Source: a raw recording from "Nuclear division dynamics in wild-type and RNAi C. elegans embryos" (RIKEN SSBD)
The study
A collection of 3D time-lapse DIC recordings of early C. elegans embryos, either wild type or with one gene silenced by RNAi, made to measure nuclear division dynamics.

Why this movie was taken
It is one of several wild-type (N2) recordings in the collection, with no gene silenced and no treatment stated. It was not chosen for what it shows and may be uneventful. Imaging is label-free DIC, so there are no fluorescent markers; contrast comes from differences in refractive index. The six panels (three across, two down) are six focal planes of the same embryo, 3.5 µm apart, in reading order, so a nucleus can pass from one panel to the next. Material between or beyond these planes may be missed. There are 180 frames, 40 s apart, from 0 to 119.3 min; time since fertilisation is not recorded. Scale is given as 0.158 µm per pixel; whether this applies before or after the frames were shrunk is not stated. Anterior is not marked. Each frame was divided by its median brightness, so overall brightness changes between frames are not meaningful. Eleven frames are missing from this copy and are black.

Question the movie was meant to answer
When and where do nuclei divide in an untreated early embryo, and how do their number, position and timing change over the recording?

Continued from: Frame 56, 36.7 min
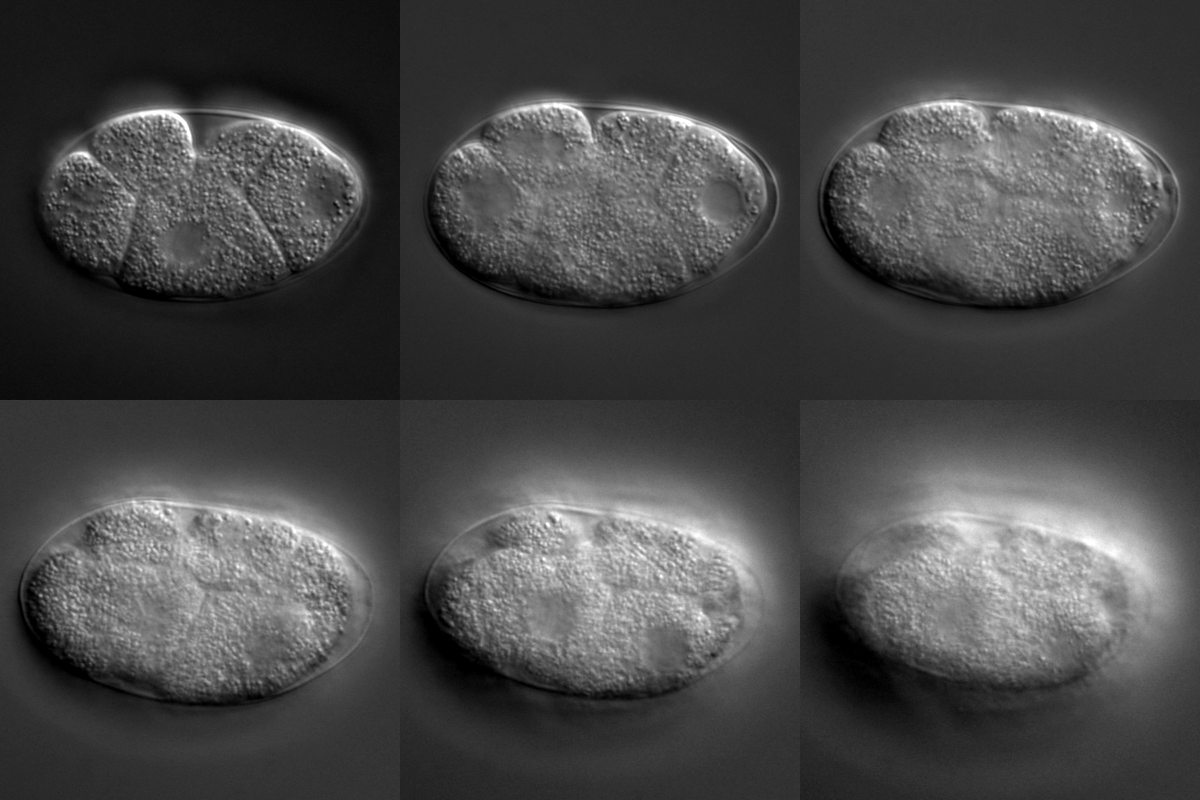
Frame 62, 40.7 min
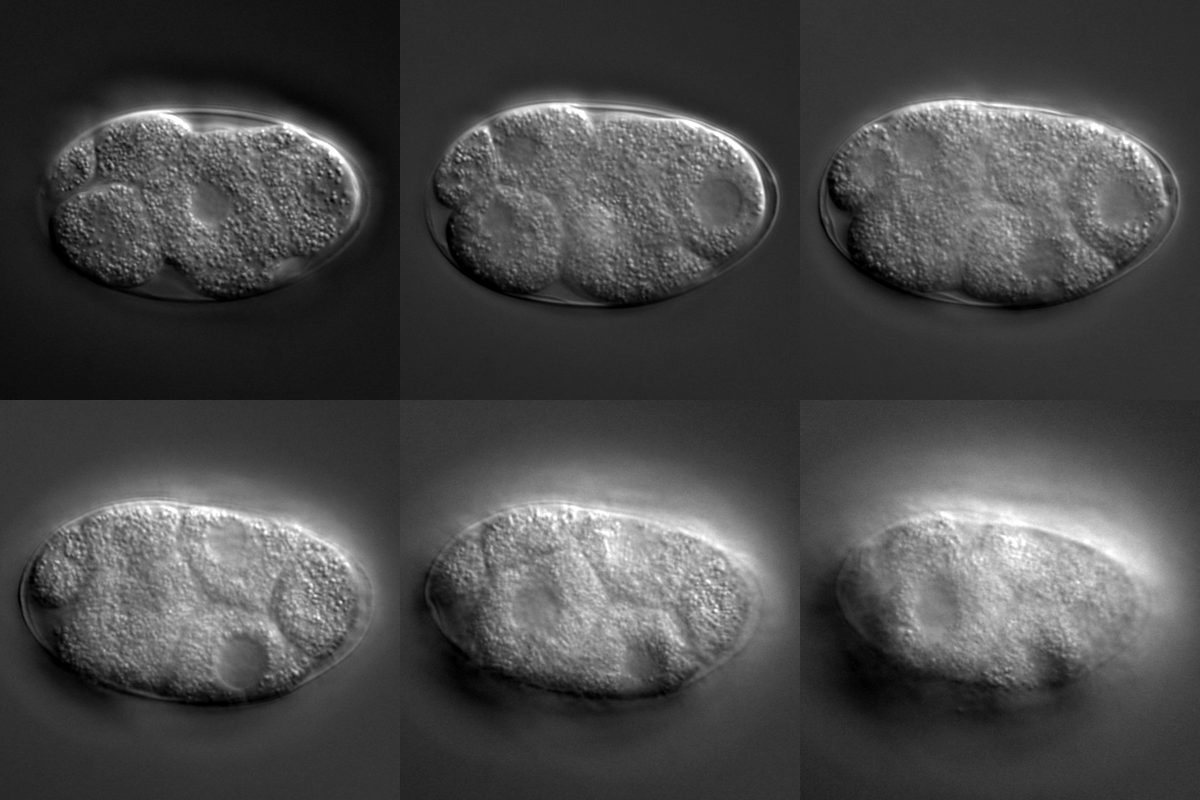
P2 has now divided, completing this round of divisions in the order AB daughters, EMS, P2 and giving about eight cells. At 38 min its granule-poor spindle area stretched dorsoventrally. A furrow then cut inward from P2's posterior surface at 38.7 min, roughly 3.5 min after EMS's first notch, and a boundary was clear by 40–40.7 min. The larger, rounded dorsal daughter is probably C and the smaller one beside E probably P3. In other work, contact with E through MES-1 and SRC-1 orients P2's polarity, so germline determinants go to P3.

E and MS have rebuilt separate nuclei, E's shallower than MS's, so EMS's division is complete despite the earlier uncertainty. The AB daughters remain in interphase, with larger, clearer nuclei that are probably replicating DNA.

The cells are also repacking: rounded C pushes into the dorsal posterior region, and the shallow ABp daughter and its nucleus shift anteriorly and ventrally, probably through division forces and changing adhesion within the rigid shell.

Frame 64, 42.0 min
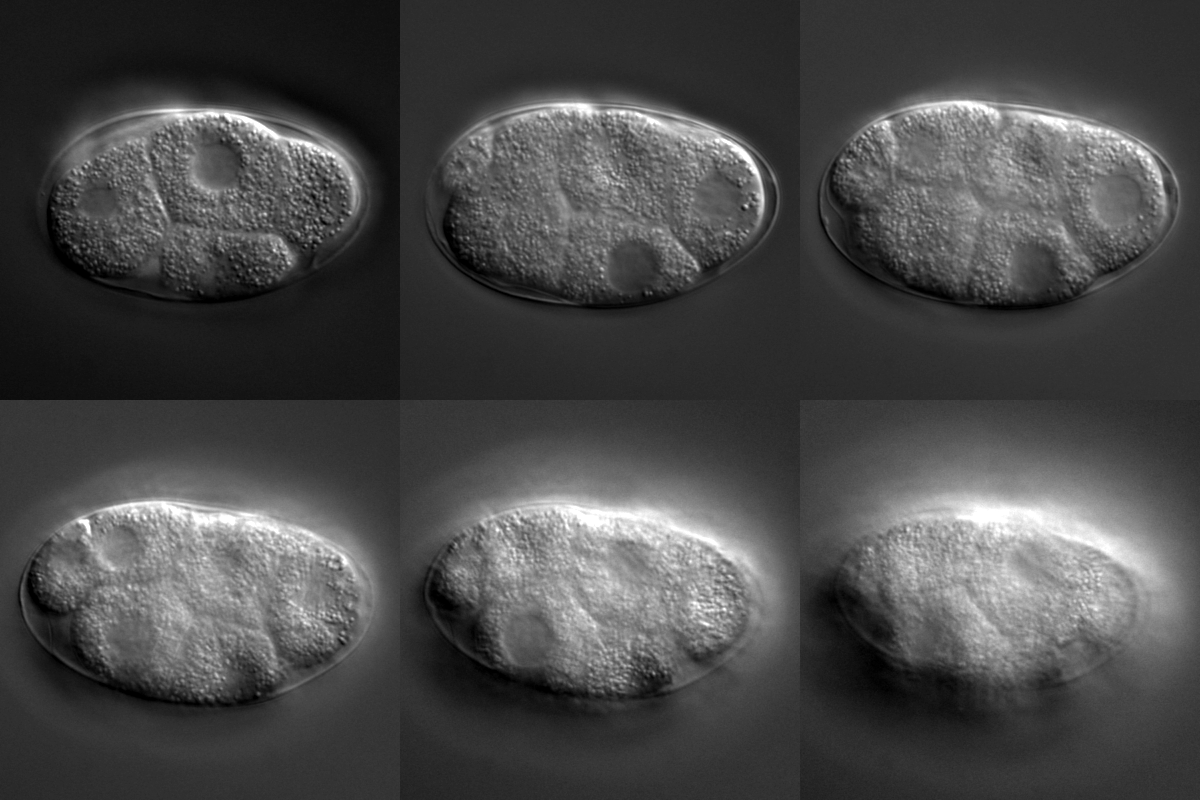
The eight-cell embryo is rolling around its long axis as the cells stay in interphase. Dorsal nuclei move toward the shallow planes: the likely deep ABa daughter shifts from the third to fifth planes into the second and third. The shallow ABp nucleus moves ventrally, MS, E and P3 sink deeper, and the deep ABp nucleus swings dorsally and slightly shallower. The anterior ABa nucleus, near the roll axis, hardly moves. One coordinated circuit fits rotation better than separate migrations, and no nucleus has divided. Embryo and shell may turn together, since the outline would not reveal it, or the cells may turn inside the shell. The cause may be mechanical settling after P2's division.

C and P3 have small, round, re-formed nuclei, supporting completed P2 division. C has flattened against the shallow ABp daughter, closing the cleft between them, probably through post-mitotic relaxation and adhesion. The ABp shift I earlier called repacking was probably partly the start of this roll.

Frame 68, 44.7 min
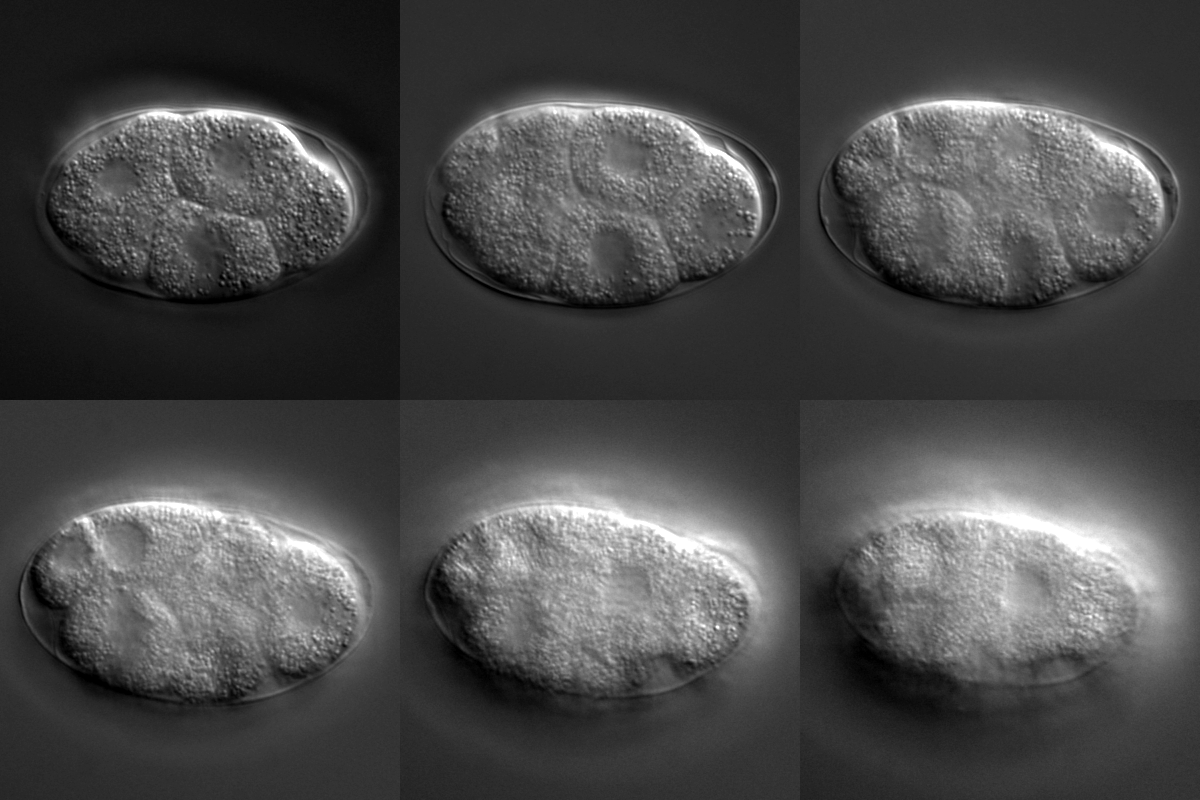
The four AB daughters are entering mitosis nearly in step, ahead of MS, E, C and P3. Their nuclei were large and sharply outlined until about 43.3 min, then roughened at different rates. By 44.7 min they are ragged or shrunken clear areas with granules pressing inward, most clearly in the dorsal ABa daughter and the deep ABp daughter. This suggests envelope breakdown about 14 min after that of ABa and ABp, but no spindle poles are resolved yet. MS, C, E and P3 still appear to have rounded nuclei, so the lineage lag persists.

The roll continued, mainly through 44 min: the dorsal ABa nucleus reached the shallowest plane, the shallow ABp nucleus extended into the second, and the deep ABp nucleus rose toward the third and fourth. The shallow ABp nucleus also drifted anteriorly while the dorsal ABa nucleus drifted posteriorly, so the cells probably rearranged as well as rotated. Rounder AB outlines and a wider anterior-ventral space beneath the shell fit mitotic rounding, driven by rising cortical tension, though rolling could contribute.

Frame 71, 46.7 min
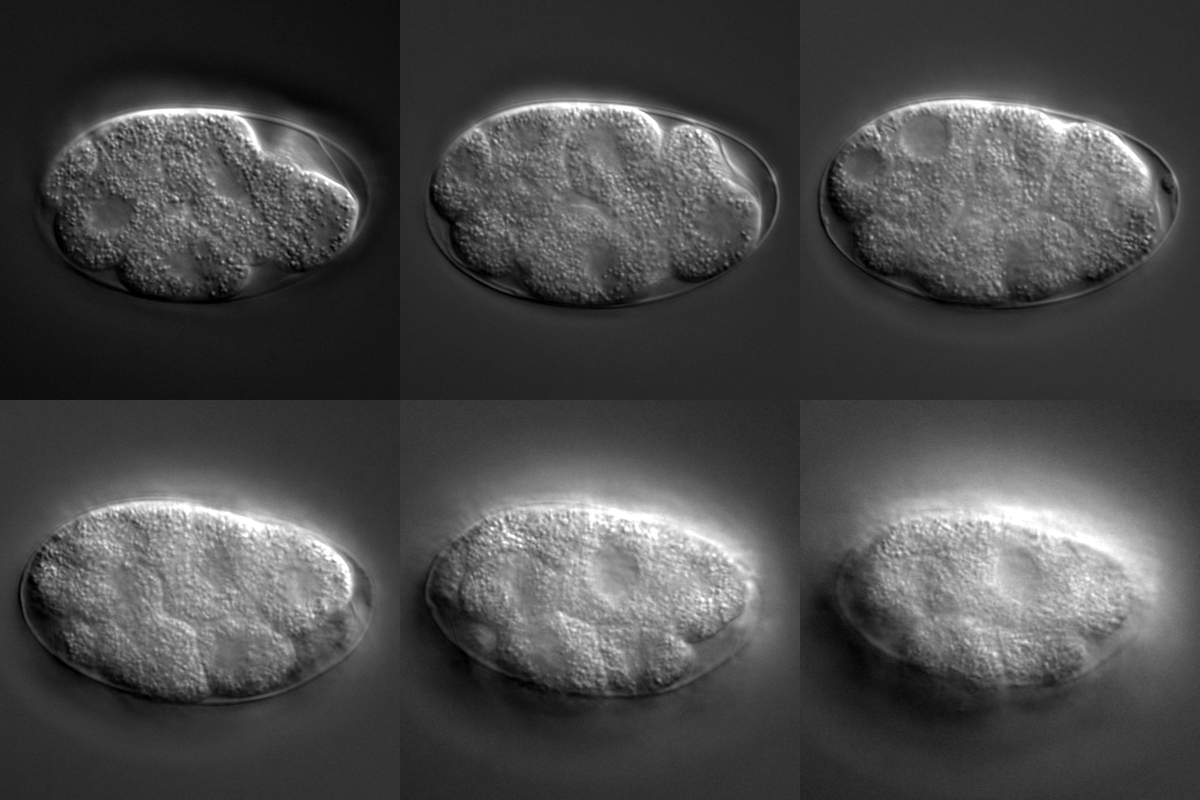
The AB daughters have moved from mitotic entry into anaphase, and the anterior ABa daughter shows it best. Its clear area has left the third plane, and separate granule-poor zones now lie shallower and deeper, the latter more ventral. These are probably the spindle poles and chromosome sets of a division oblique in depth. Clear material in the dorsal ABa daughter now extends into the fourth plane, also suggesting elongation in depth. Neither ABp daughter has clearly resolved poles, and no completed furrow is certain.

C, E, P3 and MS keep round nuclei, so they still lag.

The cells are also swinging back, opposite to the earlier roll: E and P3 rise from the fourth to the third plane, shallow C moves dorsally, and deep MS shifts slightly ventrally. Probably the elongating AB cells push their neighbours inside the rigid shell. Between 46 and 46.7 min, a deep cleft opened between the shallow ABp and anterior ABa daughters, as expected if mitotic cortical tension rounds them and shrinks their contact.

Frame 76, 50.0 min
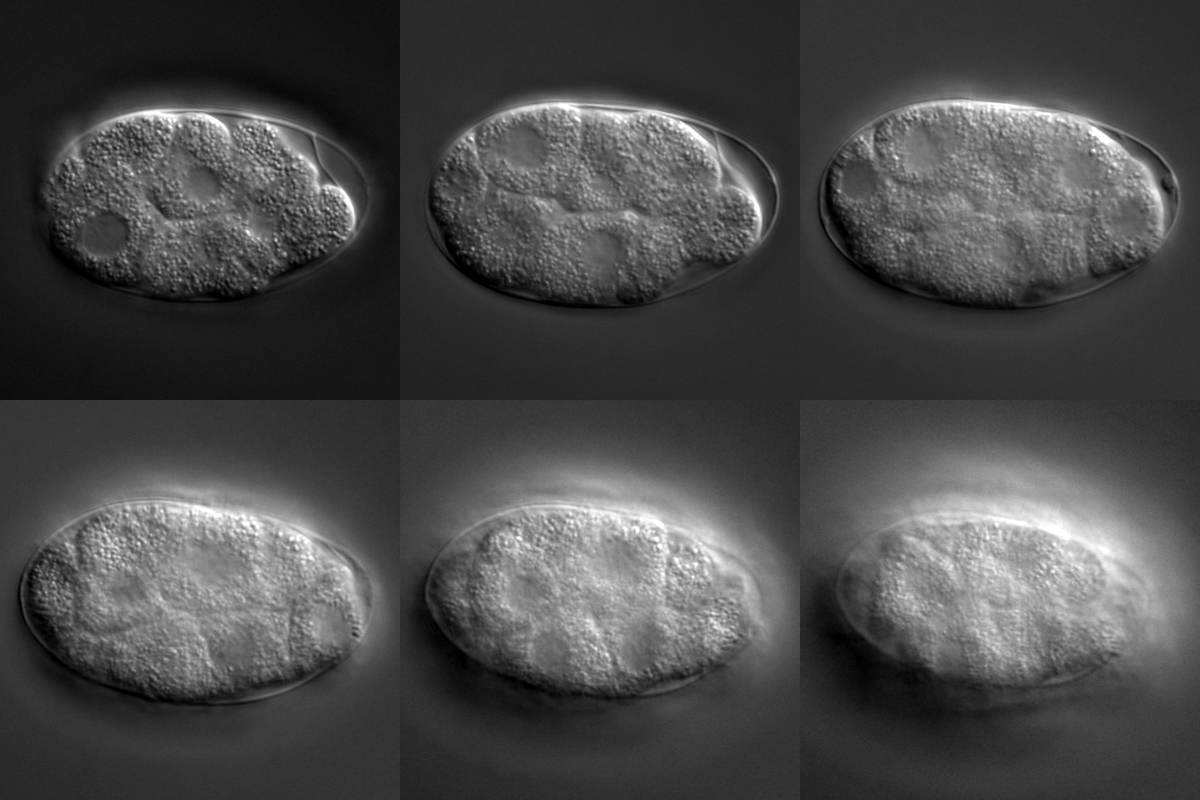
The four AB daughters have passed from anaphase through cytokinesis, giving about eight AB granddaughters and twelve cells in all, though not every sister pair can be separated between planes. The anterior ABa division is clearest: a notch pinches off a rounded cell at the anterior end by 47.3–48 min, and by 50 min a boundary separates it from its neighbour. Smaller clear areas in the AB descendants by 50 min are probably re-forming nuclei.

The cells then relax and repack. From 47.3 min an AB descendant spreads into the shallow anterior-ventral space, largely filling it by 50 min, as expected when mitotic tension falls and adhesion recovers. A lengthening contact, perhaps with small gaps, now separates ventral from dorsal cells.

The return roll continues: E reaches the second plane, MS extends into the fourth, and C shifts dorsally. C and P3 keep clear nuclei. MS's outline, sharp at 48.7 min, has blurred, perhaps marking mitotic entry, although its move in depth could also explain this; E's nucleus remains visible.

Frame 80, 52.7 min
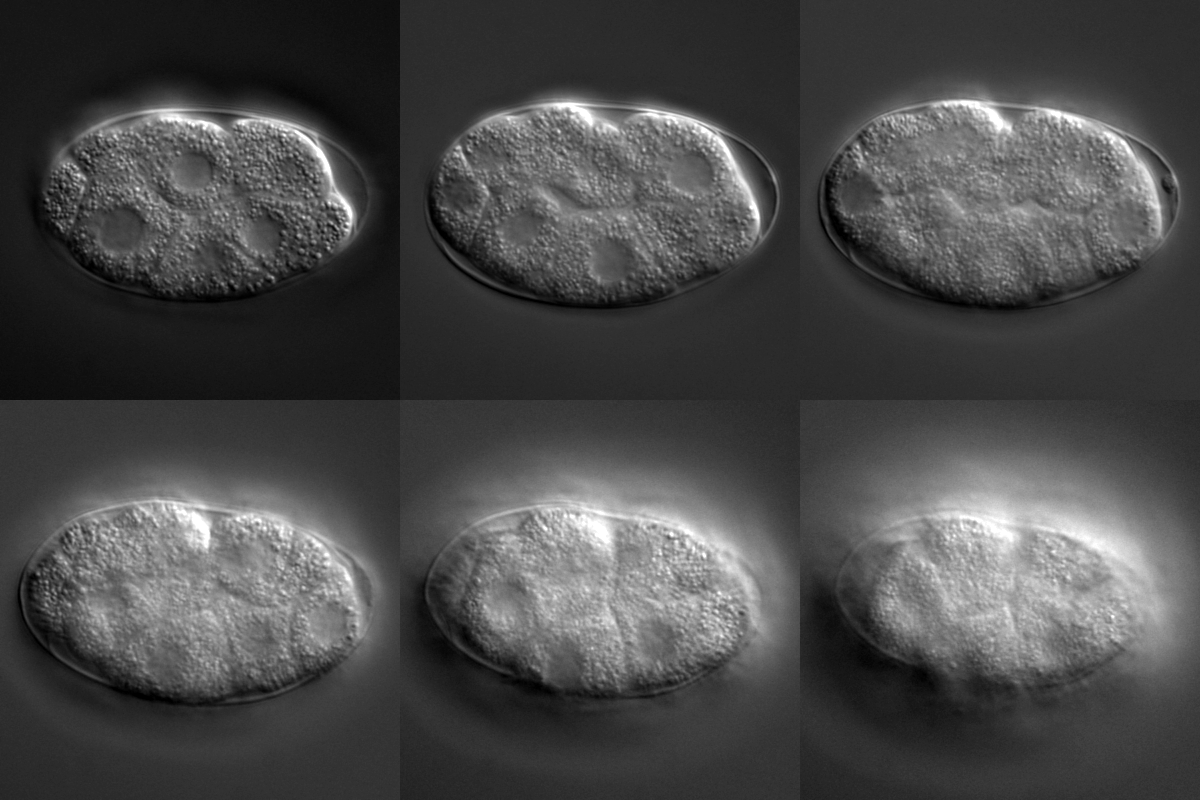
MS and E have entered mitosis while the AB granddaughters move through interphase, so the lineage order holds. MS's blurred nucleus became a clear area lengthened along the embryo axis by 50.7 min. A ventral notch visible by 51.3 min deepened at 52–52.7 min through the middle and deep planes, close to MS's former centre. It is probably MS's cytokinetic furrow, though a widening E–MS contact cleft is possible. This favours mitotic entry for the earlier blurring. E follows: its round nucleus faded by about 51.3–52 min into a lengthened clear zone, probably a spindle along the same axis, with no clear E furrow yet.

The AB descendants' small clear areas have become round, sharper nuclei, supporting completed division and probably reflecting nuclear import. C and P3 keep intact nuclei, so they still lag.

The anterior-ventral AB cell has also spread further toward the shell, with its nucleus now clear, while space has opened beneath the posterior-dorsal shell. Post-mitotic relaxation and pushing by dividing MS and E probably drive this repacking.

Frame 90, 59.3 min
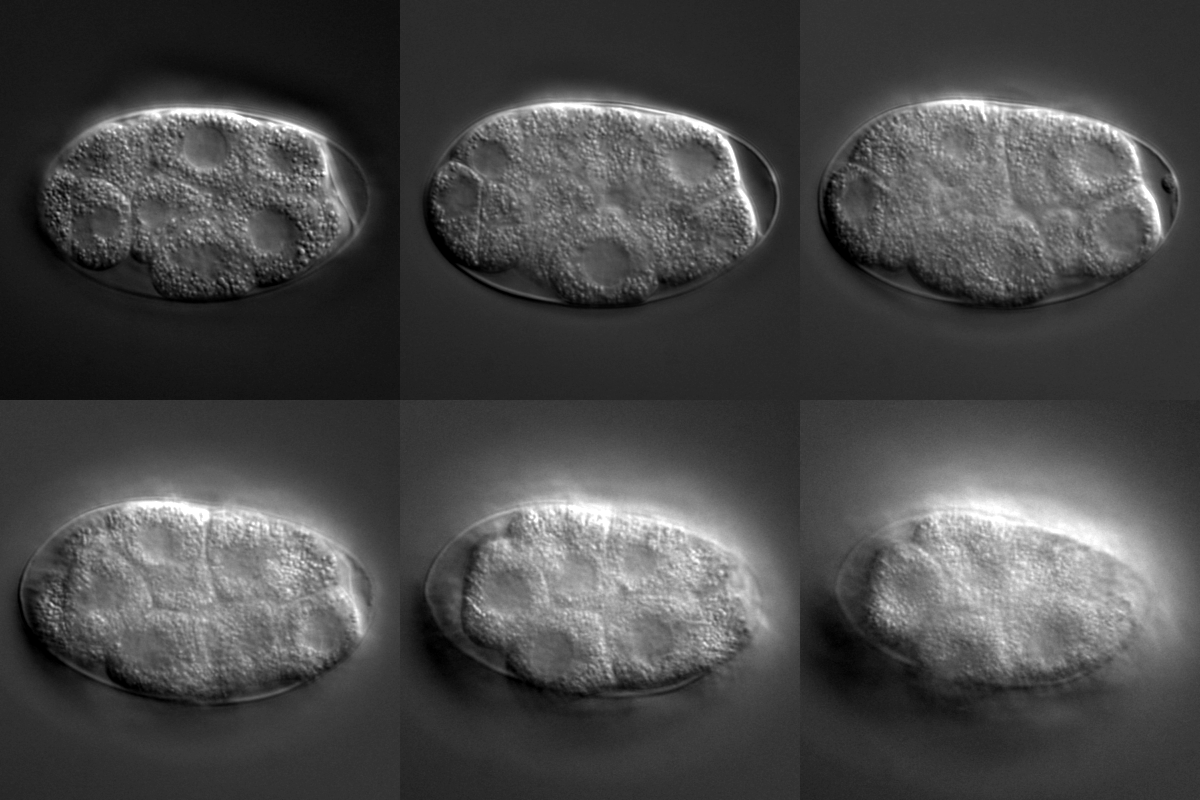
C has now divided, and E's and MS's divisions also appear complete, bringing the embryo to about fifteen cells. C's nucleus faded between 54 and 55.3 min, consistent with envelope breakdown. A dorsal notch at 56 min deepened into a boundary by 58 min, probably C's furrow. By 59.3 min a rounded posterior cell, probably Cp, and a smaller exposed cell in front of it, probably Ca, both show clear nuclei.

A nucleated cell on P3's ventral side is probably Ep, and a nucleus just anterior to it, under the ventral surface, is probably Ea. P3 keeps a round nucleus and still lags.

The ventral cleft closed by about 56 min into a straight contact, consistent with post-mitotic relaxation and renewed adhesion. In the deep planes two re-formed nuclei flank it, one on each side of the place where MS had its single nucleus. With Ea and Ep accounted for farther back, the contact most probably separates MSa from MSp.

AB descendants still have large nuclei, so they appear to be in late interphase. One bulges dorsally beside a widening gap under the shell, probably through repacking after C's division.

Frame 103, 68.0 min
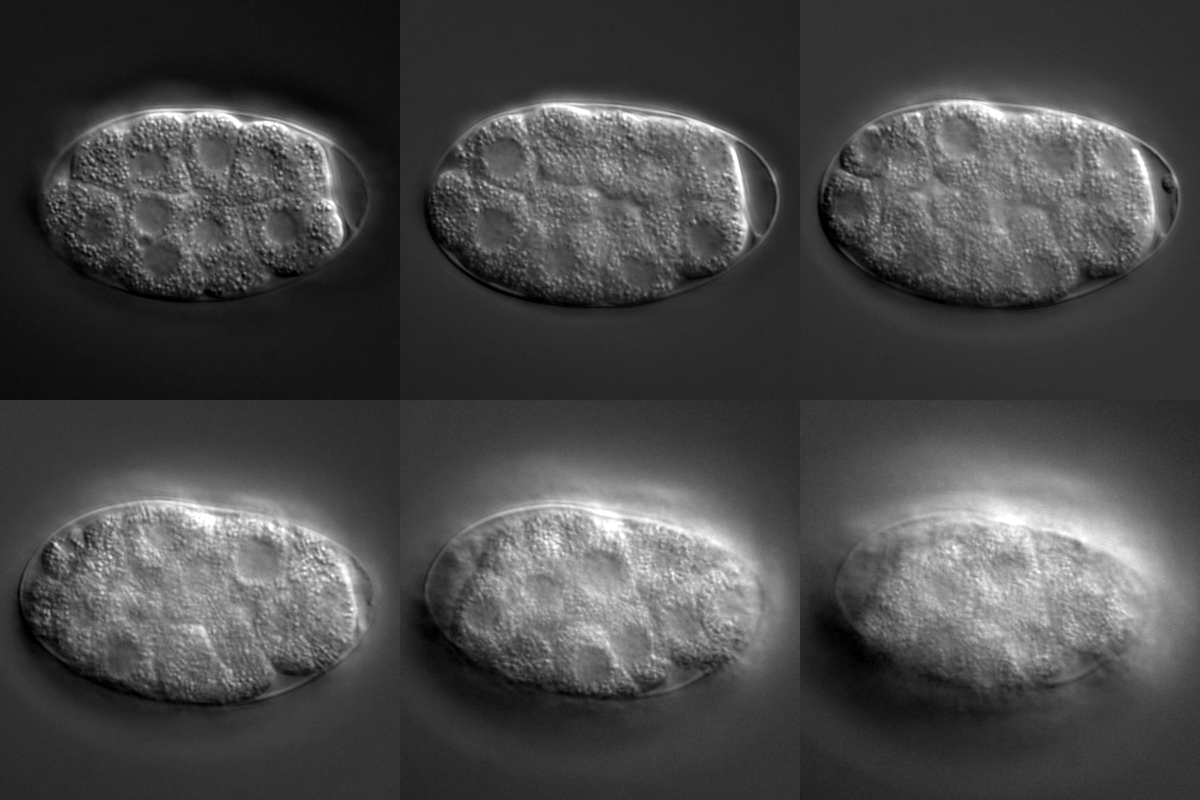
The AB lineage has completed another nearly synchronous division, taking the embryo to about 24 cells if every AB granddaughter divided. AB nuclei were mostly visible at 60.6 min but had largely faded by 62 min, when the deep anterior-dorsal cell showed a long clear zone along the embryo axis, probably its anaphase spindle. Two smaller cells with round nuclei occupied this area by 65.3–66.6 min. Breakdown at about 61 min comes roughly 16 min after the last AB round, against 13–14 min before, so the cycle is probably lengthening.

The probable MS, E and C daughters keep intact nuclei, confirming their lag. P3's nucleus blurred by 62 min, and from 65.3 min a cleft sets off a small cell at the posterior end, with a nucleated neighbour. P3 has therefore probably divided into P4 and D.

C's daughters have flattened, closing the posterior-dorsal gap, while a new gap opened under the anterior-dorsal shell, probably as AB cells rounded and repacked.

